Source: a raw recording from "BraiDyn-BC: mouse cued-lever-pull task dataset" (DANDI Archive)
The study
A shared collection linking wide-field calcium imaging of mouse neocortex to behaviour. Over 15 sessions, 25 water-restricted mice were trained to pull a lever with the right forelimb within 1 s of a tone and hold it for water.

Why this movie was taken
It is one excerpt of many, from training day 9, not chosen for its content. Head-fixed awake male VG1-GC#63 (VGluT1-Cre::Ai162, 186 days) expresses GCaMP6s in excitatory neurons; the signal is population activity through intact skull. Olfactory bulbs top, visual cortex bottom, left hemisphere left, though the picture may be rotated or mirrored. Left panel: blue-excited fluorescence, fixed contrast. Right panel: blue minus violet dF/F, reducing blood-flow signals (some remain on vessels), against each pixel's 25th percentile in the clip, -4.0% (black) to +27.9% (white). Each frame averages 9 raw frames (about 0.3 s), so faster order is lost; 0-59.4 s; no spatial scale. Tones: successful pull 19.8, 25.9, 42.5 s; too short 3.9, 15.5 s; missed 37.8, 51.7 s. Water: 20.3, 26.5, 43.0 s. Other pulls include 7.8, 11.0, 11.9, 32.3, 48.0, 56.8 s; licks often accompany pulls.

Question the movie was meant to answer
How does activity across dorsal cortex relate in time and place to tones, pulls, licking, water and body movement?

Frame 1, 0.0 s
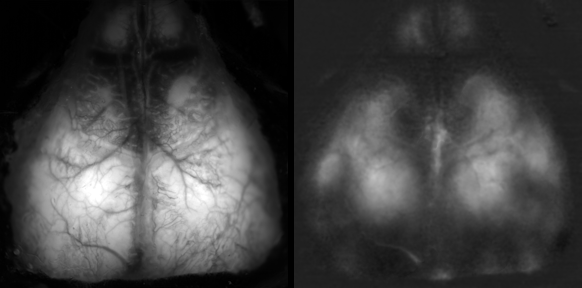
The excitatory neurons of the mouse's dorsal cortex are already active before the first listed event, the tone at 3.9 s. GCaMP6s in these VGluT1-lineage cells brightens when spiking and synaptic drive raise calcium, so each pixel sums many cell bodies, dendrites and axons, mostly from upper layers. Behind the olfactory bulbs lie frontal and motor cortex, then somatosensory cortex, with retrosplenial cortex along the midline and visual cortex at the back. In other work, pulling and licking engage motor and somatosensory areas of both hemispheres, linked by callosal and thalamic loops. The experiment asks how the tone, the pull and water recruit this network, and whether missed trials differ.

Activity now stands above baseline in nearly mirror-image territories: a large central-parietal patch, probably limb and trunk somatosensory cortex, a band reaching into frontal motor cortex, and a lateral patch, perhaps whisker or face cortex. Posterior visual and medial cortex stay low, so this is a regional sensorimotor state rather than uniform arousal. Spontaneous movement is a plausible cause, but the slow indicator could also be carrying over activity from before the clip. The bright midline streak and posterior curved line follow vessels and probably reflect residual blood signal.

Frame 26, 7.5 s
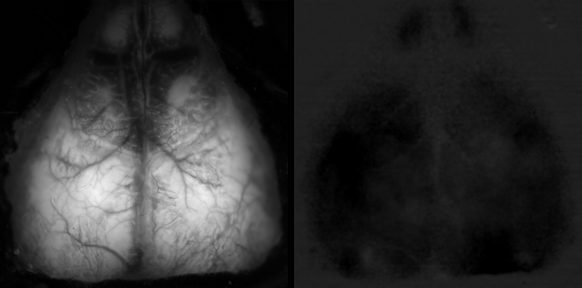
The cortex went from the opening bout, through near silence, to a second bout around the first trial. The opening activity fades by 2.4 s, and excitatory neurons are near baseline at 3.6-3.9 s. The burst appears by 4.2 s, just after the 3.9 s tone and the too-short pull and lick recorded at 4.0 s. By 5.1 s both hemispheres show strong motor and somatosensory activity, joined by posterolateral patches, probably visual areas. The territories resemble those at 0.0 s, supporting a shared movement-related network; forelimb feedback, licking and arousal probably overlap with any tone response.

Frontal cortex is stronger in the right-hand hemisphere, peaking near 17% against 12%. That is the pulling limb's own side, so no contralateral excess shows. The right-hand frontal signal is also the larger in two other sessions from this animal, so clearer bone or more indicator may contribute.

No water follows, and by 6.3 s frontal areas have fallen below baseline while parietal somatosensory cortex lingers weakly. At 7.5 s most cortex is at or below baseline, with no visible build-up before the 7.8 s pull. The olfactory bulbs are still low at 4.5 s and highest at 5.4-6.0 s, so they lag the cortex by about half a second or more; sniffing that follows the movement could explain this.

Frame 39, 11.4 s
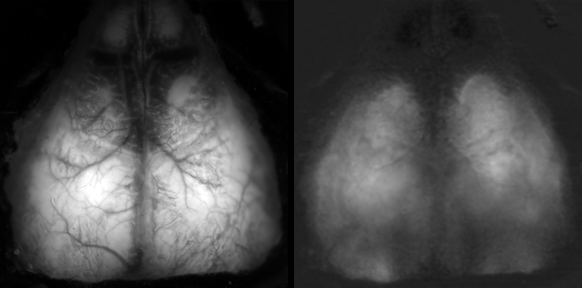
Two pulls made without a tone, at 7.8 and 11.0 s, each with a recorded lick, are accompanied by bilateral cortical bursts, so this network does not need the tone. Movement, limb feedback, licking and arousal remain candidate drives. By 8.1 s excitatory neurons have risen across sensorimotor cortex and posterior visual patches. By 8.7 s frontal cortex has dropped while parietal somatosensory cortex persists, and frontal areas are below baseline by 9.0-9.3 s.

At 9.6-10.2 s paired frontal motor and lateral areas, perhaps face or whisker cortex, light up again to about 7% while limb and visual cortex stay quiet. No tone, pull or lick is recorded then, so an unmeasured face or whisker movement, or spontaneous activity, is likely. As this event fades, at 10.2-10.8 s, a faint paired wedge beside the posterior midline, probably retrosplenial cortex, stands above the quiet lateral areas. In other work retrosplenial activity often diverges from sensorimotor activity between movements, though residual blood signal could contribute.

At 11.4 s the second pull's burst reaches farther into frontal motor cortex than the first. Licks accompany both pulls, so licking alone does not explain the difference; posture or whisking might.

The olfactory bulbs peak at 8.7-9.0 s, after the cortex, and stay low at 11.4 s, again lagging it, which would fit sniffing.

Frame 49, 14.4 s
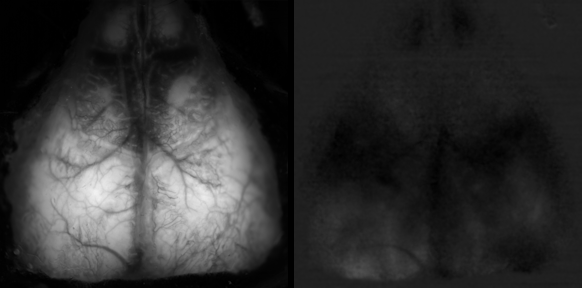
The pulls at 11.0 and 11.9 s merge into one sustained bout, in which the balance of activity shifts from front to back. Excitatory neurons in frontal motor cortex peak at 12.0 s, dip by 12.6 s and surge again at 12.9 s, while central-parietal somatosensory cortex climbs to its peak at 12.9 s. With that second surge, posterolateral cortex jumps within 0.3 s, reaching about 25% on the right-hand side, perhaps whisker or higher visual cortex. No pull, lick or tone is recorded then. Slow GCaMP6s decay lets the second pull add to the first, but a new jump a second after it needs new drive; the load sensor averages twice its session mean over 12-14 s, so continued body movement is likely.

Retrosplenial cortex rises with this bout to about 8%, well below its neighbours, so here it joins weakly rather than opposing them.

The olfactory bulbs, dark at 11.4 s, rise from 11.7 s, peak near 13.2 s and outlast frontal activity at 13.5 s. This repeated lag fits sniffing, possibly paired with whisking, though neither is visible here.

Frontal cortex fades first and posterior visual cortex last. By 14.4 s sensorimotor cortex is below baseline, so drive has probably dropped sharply, although residual blood signal may deepen the dip.

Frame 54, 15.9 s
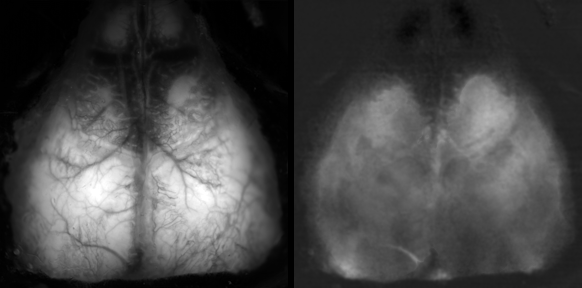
Frontal motor cortex becomes active before the trial, and the wider cortex joins abruptly around it. By 15.0 s, half a second before the 15.5 s tone, excitatory neurons in paired frontal patches have risen, more strongly in the right-hand hemisphere. This cannot be a response to the tone, and the first lick contact is recorded only at 15.7 s. Preparation, or a whisker or postural movement, is therefore more likely than licking, but the frames cannot separate these.

The patches hold through 15.6 s while most other cortex stays quiet, apart from a posterior focus at the left-hand visual edge. By 15.9 s, with licking and the pull under way, calcium has jumped bilaterally across motor, somatosensory and posterior cortex, highest frontally. Tone input, the too-short pull, limb feedback and arousal all probably overlap here. Medial posterior cortex also rises, again joining at a lower level than its neighbours, although bright vessel lines suggest some residual blood or brain-motion signal.

The olfactory bulbs darken by 15.0 s and stay low through the cortical surge, again supporting a separate or delayed drive.

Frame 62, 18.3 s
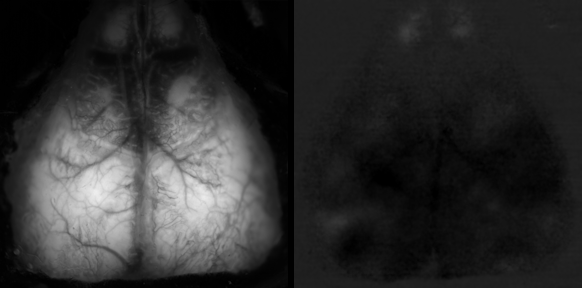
The bout around the too-short pull runs its course without water, and excitatory activity again passes from front to back before collapsing. Frontal motor cortex is strongest around 16.2-16.5 s. By 16.8 s parietal somatosensory and posterolateral visual cortex have brightened in both hemispheres, and by 17.4 s the visual edges outlast the fading frontal areas. This repeats the 12-14 s sequence, perhaps as early motor drive gives way to limb and whisker feedback or arousal.

Medial posterior cortex, probably retrosplenial, looks like a low wedge by 16.8 s only because its neighbours have brightened more: it stays about 5-6% above baseline until 17.1 s. It therefore takes part throughout the bout at a lower level. The midline streak flares at 16.2 s and is dark by 16.8 s, following the venous sinus, so it is probably blood or motion signal.

The olfactory bulbs brighten after the frontal peak and remain slightly raised at 18.3 s, again lagging the cortex. Most cortex has by then fallen below baseline; the steep drop after 17.4 s probably combines lost drive with a delayed residual blood signal. No new build-up precedes the 19.8 s tone yet.

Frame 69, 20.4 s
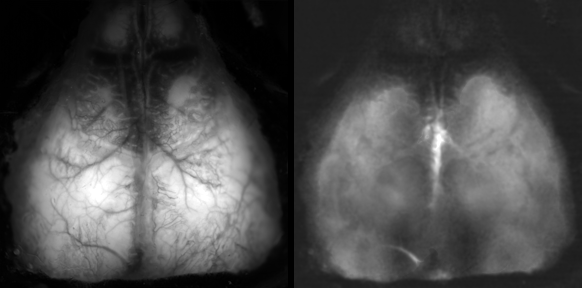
The mouse's cortex goes from a quiet, faintly patterned state to a broad bilateral burst within about 0.3 s of the tone at 19.8 s and almost as soon as the pull begins at 20.0 s. Excitatory neurons reach their low at 18.6 s; sensorimotor activity then recovers only slightly, so the strong frontal lead before the 15.5 s tone is not repeated. By 20.1 s frontal motor and somatosensory cortex have risen together in both hemispheres, mostly ahead of water at 20.3 s and of the first lick at 20.4 s. Reward therefore cannot have started the burst; tone-evoked drive, the pull and arousal probably overlap. At 20.4 s activity is stronger and reaches the posterolateral visual areas, with the first water perhaps adding to it, while retrosplenial cortex stays comparatively low.

The midline sinus and a posterior vessel flare alongside the calcium. That is early for a neurally driven vascular response, yet the brain's residual sideways shift is negligible at this moment. Vertical movement, or blood squeezed from the sinus as the animal tenses, fits better.

The olfactory bulbs dip from 18.6 s and recover towards baseline only as the cortex surges, again out of step with it.

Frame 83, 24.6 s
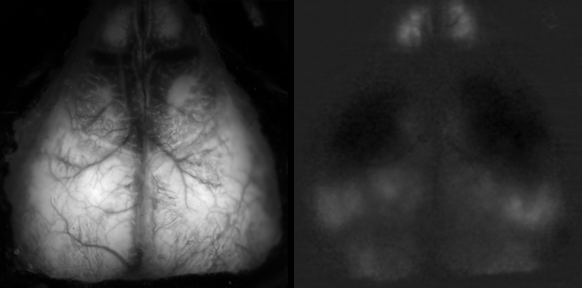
The rewarded trial keeps the cortex active for over 3 s, longer than the burst after the unrewarded pull at 15.5 s. Drinking and the limb could both supply the extra drive: licks are recorded at 20.4-21.8 s, and the lever is pulled from 20.0 to 22.5 s.

The active population shifts meanwhile. Posterior visual cortex quiets by 21.0 s, while excitatory neurons in the paired central-parietal patches, probably limb and trunk somatosensory cortex, intensify to about 18% as frontal motor activity dips near 21.9 s. They stay there until 23.4 s, well after the last lick, so limb or postural feedback fits better than drinking alone. Frontal activity partly recovers at 22.5 s, as the lever is released, so drive was renewed rather than simply decaying. A posterolateral band then lights up, stronger in the right-hand hemisphere and highest at 23.4-23.7 s. It lies in front of quieter visual cortex, so whisker or posterior parietal cortex fits better than visual. Body movement over 22-24 s is nearly three times the session mean, so a posture change around release could drive both.

Frontal cortex then collapses below baseline by 24.6 s while the posterolateral patches persist. The olfactory bulbs rise from 20.1 s and peak near 24.0 s as the cortex fades, perhaps reflecting sniffing.

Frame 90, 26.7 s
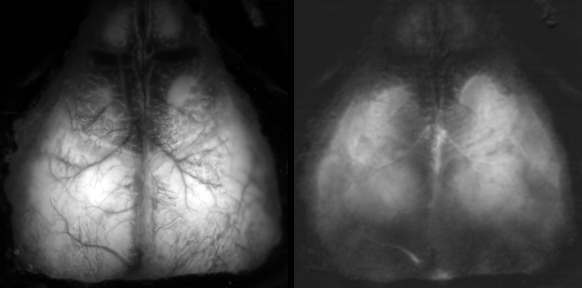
The second rewarded trial recruits the cortex from front to back, starting from a nearly reset state. The last posterolateral and parietal activity fades through 25.2 s while frontal cortex climbs out of its dip. By 25.8 s, around tone onset, excitatory neurons are only faintly active in frontal, lateral and parietal patches, so any lead before the tone is weak.

By 26.1 s paired frontal motor areas stand out, as the first lick is recorded and before water at 26.5 s. Reward therefore cannot have started the burst; tone, licking and the pull at 26.3 s overlap as drives. Somatosensory cortex joins by 26.4 s. At 26.7 s activity is stronger still, somewhat more in the right-hand hemisphere, while retrosplenial and visual cortex stay low; the visual spread at 20.4 s is therefore not a fixed part of a successful trial.

The sinus and posterior vessel flare with the first frontal rise at 26.1 s, again too early for a neurally driven vascular response. The olfactory bulbs fall from their 24.0 s peak to baseline by 25.2 s, with a half-decay of about 0.6 s. That is within the range for GCaMP6s in cortical neurons of other transgenic mice (PMC4177405), so a neural signal, perhaps from sniffing, remains plausible.

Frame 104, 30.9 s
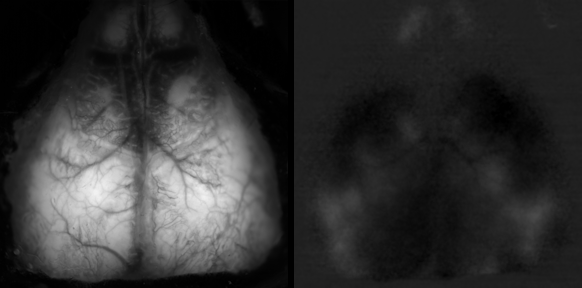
The second rewarded trial replays the first almost step for step, so the cortex seems to follow a repeatable sequence after water rather than a simple decay. Excitatory activity peaks across motor and somatosensory cortex near 27.0-27.3 s. Frontal cortex dips by 28.2 s while central-parietal patches persist, then partly recovers at 28.5 s. The posterolateral band peaks at 29.7 s, again stronger in the right-hand hemisphere, as visual cortex joins. These delays after water, about 1.7, 2.0 and 3.2 s, nearly match the first trial. The lever was also released about 2.2 s after water in both trials, and licks end at 28.4 s here, so the late steps may follow release and a posture change rather than water itself; body movement stays over twice the session mean.

Frontal cortex is near baseline by 30.3 s and well below it at 30.9 s, with only faint posterolateral activity left. This probably combines lost drive with residual blood signal.

The olfactory bulbs rise from 26.4-26.7 s, peak near 27.6 s, just after the frontal peak, and stay raised through 30.3 s. In the first trial they had begun rising around the pull, and they rise in unrewarded bouts too, so movement-linked sniffing fits better than a response to reward.

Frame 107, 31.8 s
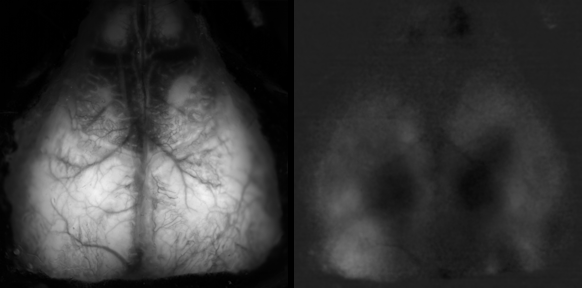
The cortex leaves its post-reward dip in a different pattern, with visual cortex active while limb cortex is quiet. Excitatory neurons in frontal motor cortex recover from well below baseline at 30.9 s to slightly above it by 31.5 s. At the same time the central-parietal patches, probably limb and trunk somatosensory cortex and the mainstay of both rewarded bouts, sink into paired low areas. Limb feedback has probably stopped: no pull is recorded after 29.0 s and body movement over 30-32 s is about a third of the session mean. Delayed blood signal could deepen the dip.

The posterolateral activity fades on the right-hand side, while visual cortex in the left-hand hemisphere brightens from 31.5 s and is the strongest area at 31.8 s. Such one-sidedness argues against general arousal alone; input through the opposite eye or spontaneous visual activity is possible. A similar left-hand visual focus, with weak frontal activity, preceded the 15.5 s tone.

The frontal rise precedes the 32.3 s pull, so preparation is possible but unproven. The olfactory bulbs have sunk steadily from about 9% at 30.0 s to just below baseline at 31.5 s, trailing the frontal cortex as in earlier bouts.

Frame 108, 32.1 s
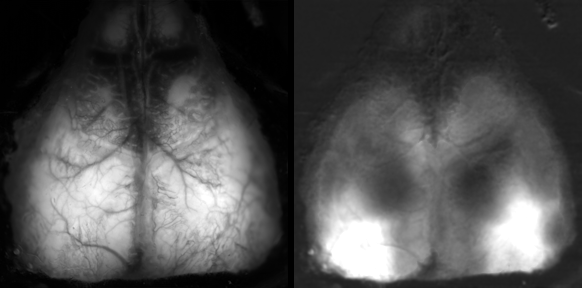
The visual cortex of both hemispheres fires in a strong burst within about 0.3 s, while limb somatosensory cortex rises only slightly. Excitatory neurons there go from weak, left-weighted activity at 31.8 s to the top of the dF/F range, and the right-hand patch reaches forward into posterolateral cortex. The right side joining so fast weakens my one-sided-input reading: the left-hand area probably only led.

Frontal motor and medial cortex rise modestly, but the cores of the paired central-parietal areas reach only 2-4%, unlike the earlier trial bursts. Limb feedback is therefore an unlikely driver. A lick contact is recorded at 32.1 s, and the 0.3 s average may include the start of the 32.3 s pull, so the burst may belong to the onset of movement. In two other sessions from this animal, visual bursts of this size often accompany pulls, and in other work arousal and movement boost visual cortex. An eye or whisker movement, a light change or a spontaneous visual event remains possible.

Sharp relief along vessels and outside the brain indicates movement, which cannot easily explain such broad, smooth patches.

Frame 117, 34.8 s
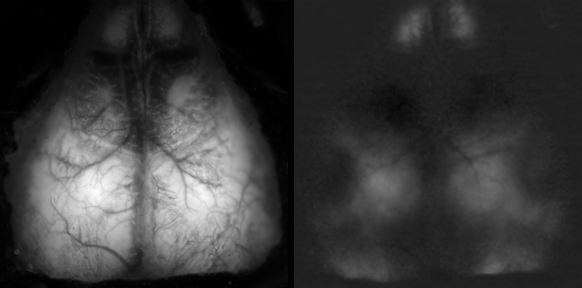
The self-initiated pull at 32.3 s replaces the visual burst with the familiar sensorimotor bout. By 32.4 s excitatory neurons have risen across frontal and lateral cortex of both hemispheres. The central-parietal patches, probably limb and trunk somatosensory cortex, fill in by 32.4-33.0 s and are the strongest cortical areas from 33.6 s. They hold to 34.2 s while frontal cortex declines; the lever is pulled until 33.7 s and again at 34.0 s, so limb feedback or posture fits, plus slow GCaMP6s accumulation. With no water, frontal cortex fades by 34.2 s without the partial recovery seen after both rewards, and is near baseline at 34.8 s. Parietal activity lingers, so its persistence does not require reward.

Visual cortex falls from the top of the range to about 19% at 32.4 s, 11% at 32.7 s and 9% at 33.0 s. That decay over 0.9 s is compatible with GCaMP6s, and similar visual bursts in this animal's other sessions decay alike, so a largely neural response at 32.1 s remains the simplest reading. A weak posterior visual edge persists.

The olfactory bulbs rise through the bout, peak near 33.9 s and outlast frontal activity, again lagging the cortex.

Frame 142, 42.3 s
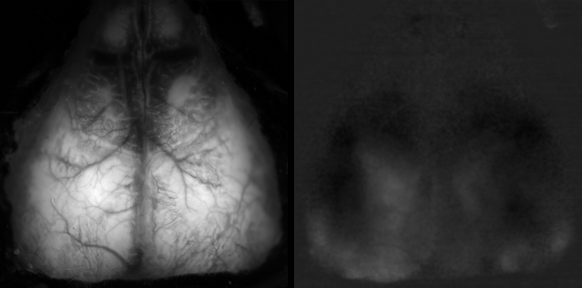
The missed tone at 37.8 s is accompanied by one of the broader cortical bursts so far, so strong recruitment does not require a successful pull. Beforehand, limb somatosensory cortex falls from its 34.8 s activity to well below baseline by 37.2 s, while left-hand visual cortex is weakly active, resembling the quiet-limb pattern at 31.8 s.

Frontal, lateral and medial areas are faintly raised at 37.5 s, before the tone. By 37.8 s frontal and lateral cortex have reached about 8-10%, and by 38.4 s excitatory neurons are active across frontal, somatosensory and lateral cortex, with frontal cortex stronger in the right-hand hemisphere. A lick is recorded at 37.9 s, so hearing the tone, licking and arousal overlap as drives, though the faint lead suggests movement had begun; sharp vessel relief hints at motion. Little remains by 39.9 s, whereas parietal cortex was still strong about 2 s after both rewarded tones, when the mouse was drinking and holding the lever.

A weaker bout at 41.1 s has no recorded pull or lick. At 42.3 s, frontal and lateral cortex are below baseline just before the next tone, with only weak parietal and visual activity.

The olfactory bulbs peak at 39.0 s and are brighter at 39.9 s than at 38.4 s, again lagging the cortex.

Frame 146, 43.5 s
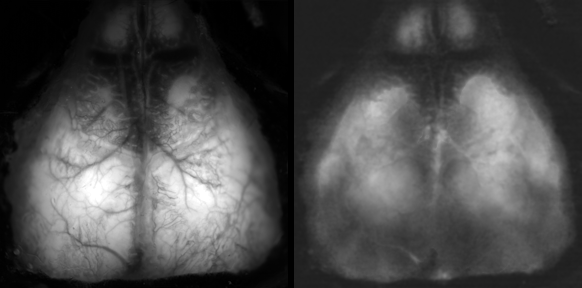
The third rewarded trial recruits sensorimotor cortex from a quiet state, with no frontal build-up before the tone at 42.5 s. At 42.6 s excitatory neurons in frontal cortex are still below baseline. By 42.9 s frontal, lateral and central-parietal areas have risen in both hemispheres. The pull and licking are both recorded from 42.7 s, before water at 43.0 s, so tone, movement and arousal are the likely starters, although this 0.3 s average probably also includes the first water. The left-hand parietal patch is strongest first, but it was already weakly active, so this need not mark the pulling limb's input. Frontal cortex overtakes it by 43.2-43.5 s, more strongly in the right-hand hemisphere, when drinking may add drive.

Medial frontal, retrosplenial and most visual cortex stay comparatively low, as in the second rewarded trial, so recruitment is selective.

The olfactory bulbs begin to rise with the cortex at 42.9 s, so their lag does not always apply to onset, though they are still climbing at 43.5 s as frontal cortex peaks. Sniffing that starts with the movement would fit, but the posterior vessel flare makes some motion contribution possible.

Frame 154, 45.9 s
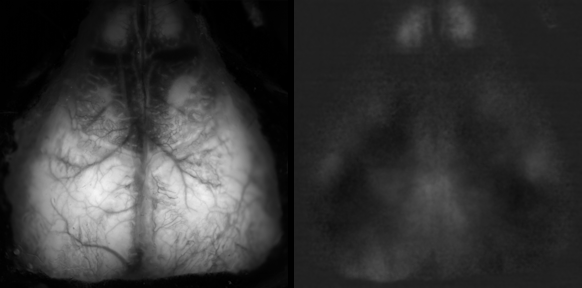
The third rewarded bout ends sooner than the first two, and the network swaps lateral sensorimotor activity for a brief medial state. Excitatory neurons in frontal cortex stay strong to 43.8 s, then fade by 44.4 s, while the central-parietal patches, probably limb and trunk somatosensory cortex, persist to 45.0 s, close to lever release at 44.8 s. Frontal cortex only levels off near 45.3 s instead of recovering, and only a small posterolateral focus appears in the right-hand hemisphere near 44.4-44.7 s. By 45.9 s, 2.9 s after water, when that band was nearing its peak in the second trial, frontal and lateral cortex are back at about baseline. The post-water sequence I called repeatable at 30.9 s is therefore not fixed. Licks are again recorded for about 1.6 s after water and body movement is high, so posture, or the slightly shorter pull, may differ.

As lateral areas sink, a smooth paired wedge, probably retrosplenial cortex, rises slightly after 45.6 s. It resembles 10.2-10.8 s and appears after the sinus streak has gone, which favours neural activity, though residual blood signal remains possible. Left-hand visual cortex is weakly active.

The olfactory bulbs stay raised while the cortex quiets, consistent with a separate or delayed drive.

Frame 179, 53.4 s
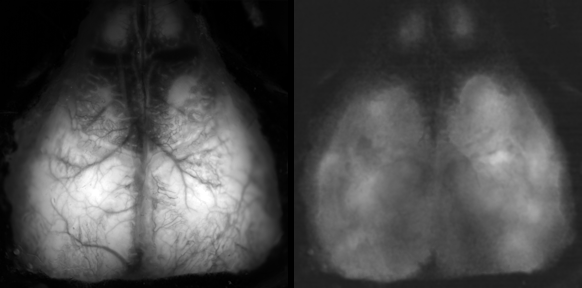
The second missed tone, at 51.7 s, finds the cortex quiet and leaves it mostly so for about a second, which weakens my case for the tone itself as a main driver. Excitatory neurons are near or below baseline at 52.2-52.5 s, whereas successful trials were already in a burst by then. The broad burst starts at 52.8 s, when a late pull (52.7-53.2 s) and licks are recorded, so it goes with the movement rather than the tone. At 53.4 s it is stronger in the right-hand hemisphere, with a compact focus there, perhaps limb cortex; vessels beside it mean that motion may sharpen it.

Earlier, bilateral sensorimotor activity is present by 47.7 s, ahead of the 48.0 s pull but with licks recorded from 47.4 s; visual cortex joins later, and frontal cortex is below baseline by 49.8 s. At 50.4-51.0 s right-hand visual cortex is strongly active alone while limb cortex is suppressed, so this quiet-limb visual state is not tied to the left-hand side. At 51.3 s left-hand visual cortex joins, with a left-hand lateral patch, probably whisker cortex, and an oblique strip nearer the midline, perhaps its motor partner; both last to 51.9 s. Beginning before the tone, this could be whisker or opposite-eye input, or spontaneous activity.

The olfactory bulbs again outlast the cortex at 49.8 s.

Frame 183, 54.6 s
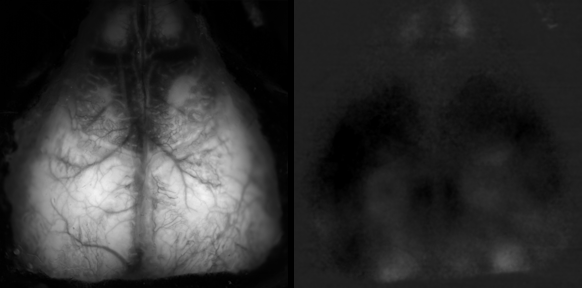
The unrewarded bout after the missed tone collapses front to back, leaving visual cortex as the main active area. Excitatory neurons stay broadly active at 53.7 s, when a posterolateral band stands out in the right-hand hemisphere, so that band does not require reward. Frontal and lateral activity drops by 54.0 s, while the central-parietal patches, probably limb and trunk somatosensory cortex, fade more slowly. With no drinking, movement-related drive probably ends quickly, but the below-baseline dip by 54.3-54.6 s is steep for GCaMP6s and may include residual blood signal.

The compact right-hand focus persists at 54.0 s, after most vessel relief has softened, which favours local limb activity over motion alone.

At 54.6 s paired visual patches remain in both hemispheres, while small paired medial areas, perhaps retrosplenial cortex, are low. The medial rise at 45.9 s is therefore not an automatic result of lateral quieting. The olfactory bulbs brighten at 53.7 s and again outlast frontal cortex.

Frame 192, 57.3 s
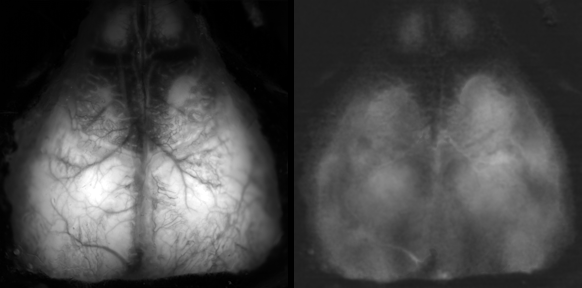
The cortex produces a brief frontal-lateral event, then a separate whole-network burst with the 56.8 s pull. Frontal and lateral cortex climb out of a deep dip between 55.2 and 55.5 s. At 55.8 s, excitatory neurons in paired frontal motor and lateral patches, perhaps face or whisker cortex, are active while limb and visual cortex sit below baseline. No tone, pull or lick is recorded there, so whisking or spontaneous activity is more plausible than licking; the event resembles 9.6-10.2 s. At 56.1 s retrosplenial cortex rises too while limb cortex stays low. All of this has largely faded by 56.4 s, arguing against a steady preparatory ramp to the pull.

By 56.7 s medial frontal, lateral and retrosplenial areas lead the new burst, and by 57.0 s both hemispheres are broadly active. The central-parietal patches start from below baseline and strengthen through 57.3 s, again fitting limb feedback or a posture change. The compact right-hand focus returns with this pull, supporting limb cortex, although vessel relief leaves some motion contribution possible.

The olfactory bulbs, dark through 56.4 s, begin to brighten with the cortex by 56.7-57.0 s, another exception to their lag at onset.

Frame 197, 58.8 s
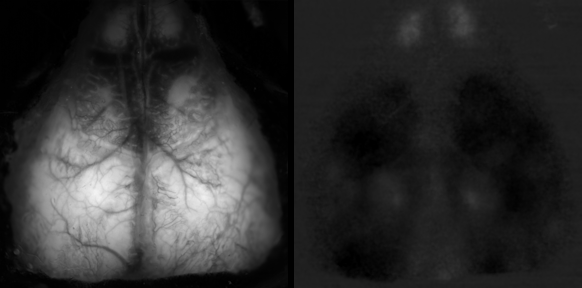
The burst around the 56.8 s pull runs its course without water, passing through visual cortex before only limb cortex is left. At 57.6 s excitatory neurons are strongly active across frontal and central-parietal cortex, more so frontally on the right-hand side. The compact focus there stays bright after the posterior vessel flare has gone, which strengthens the case for limb cortex over motion.

By 57.9 s frontal activity is fading as visual cortex flares, mainly in the right-hand hemisphere, perhaps from visual input or movement-related drive. By 58.8 s visual cortex is below baseline. Its signal halves in about 0.35 s, quick but within the range reported for GCaMP6s in other transgenic mice (PMC4177405), so loss of drive may suffice without a blood signal. Small paired foci in the parietal patches, perhaps hindlimb or trunk cortex, persist faintly, so visual cortex is not always last to quiet, unlike at 14.4 and 54.6 s.

The olfactory bulbs peak near 57.9-58.2 s and outlast frontal cortex, so the exception I noted at 57.3 s applies to their onset, not their peak.

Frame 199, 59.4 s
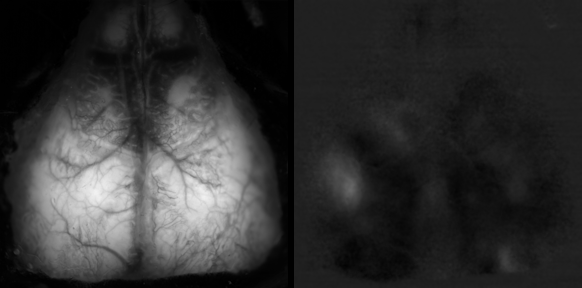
The left-hand hemisphere produces a small, one-sided event out of the post-pull dip, unlike the bilateral bursts that accompany pulls. The limb foci in parietal cortex weaken by 59.1 s, when most of the cortex is at or below baseline. By 59.4 s excitatory neurons in a lateral patch, probably whisker or other somatosensory cortex, have risen clearly, with a weaker oblique strip nearer the midline, perhaps motor cortex. The same pair was active on this side at 51.3-51.9 s, so it is a recurring unit, and no pull or lick is recorded at either time. In other work, touching whiskers on one side activates the opposite barrel cortex and then its connected motor area, so whisker contact is plausible, though spontaneous activity would fit too.

A small visual focus appears in the right-hand hemisphere, so local circuits can engage separately. Little vessel relief accompanies these patches, which argues against motion. The clip ends here, so their duration is unknown.

The olfactory bulbs decline from about 7% at 58.2 s to baseline at 59.1 s, slowly enough for GCaMP6s, so their outlasting of frontal cortex can be neural.

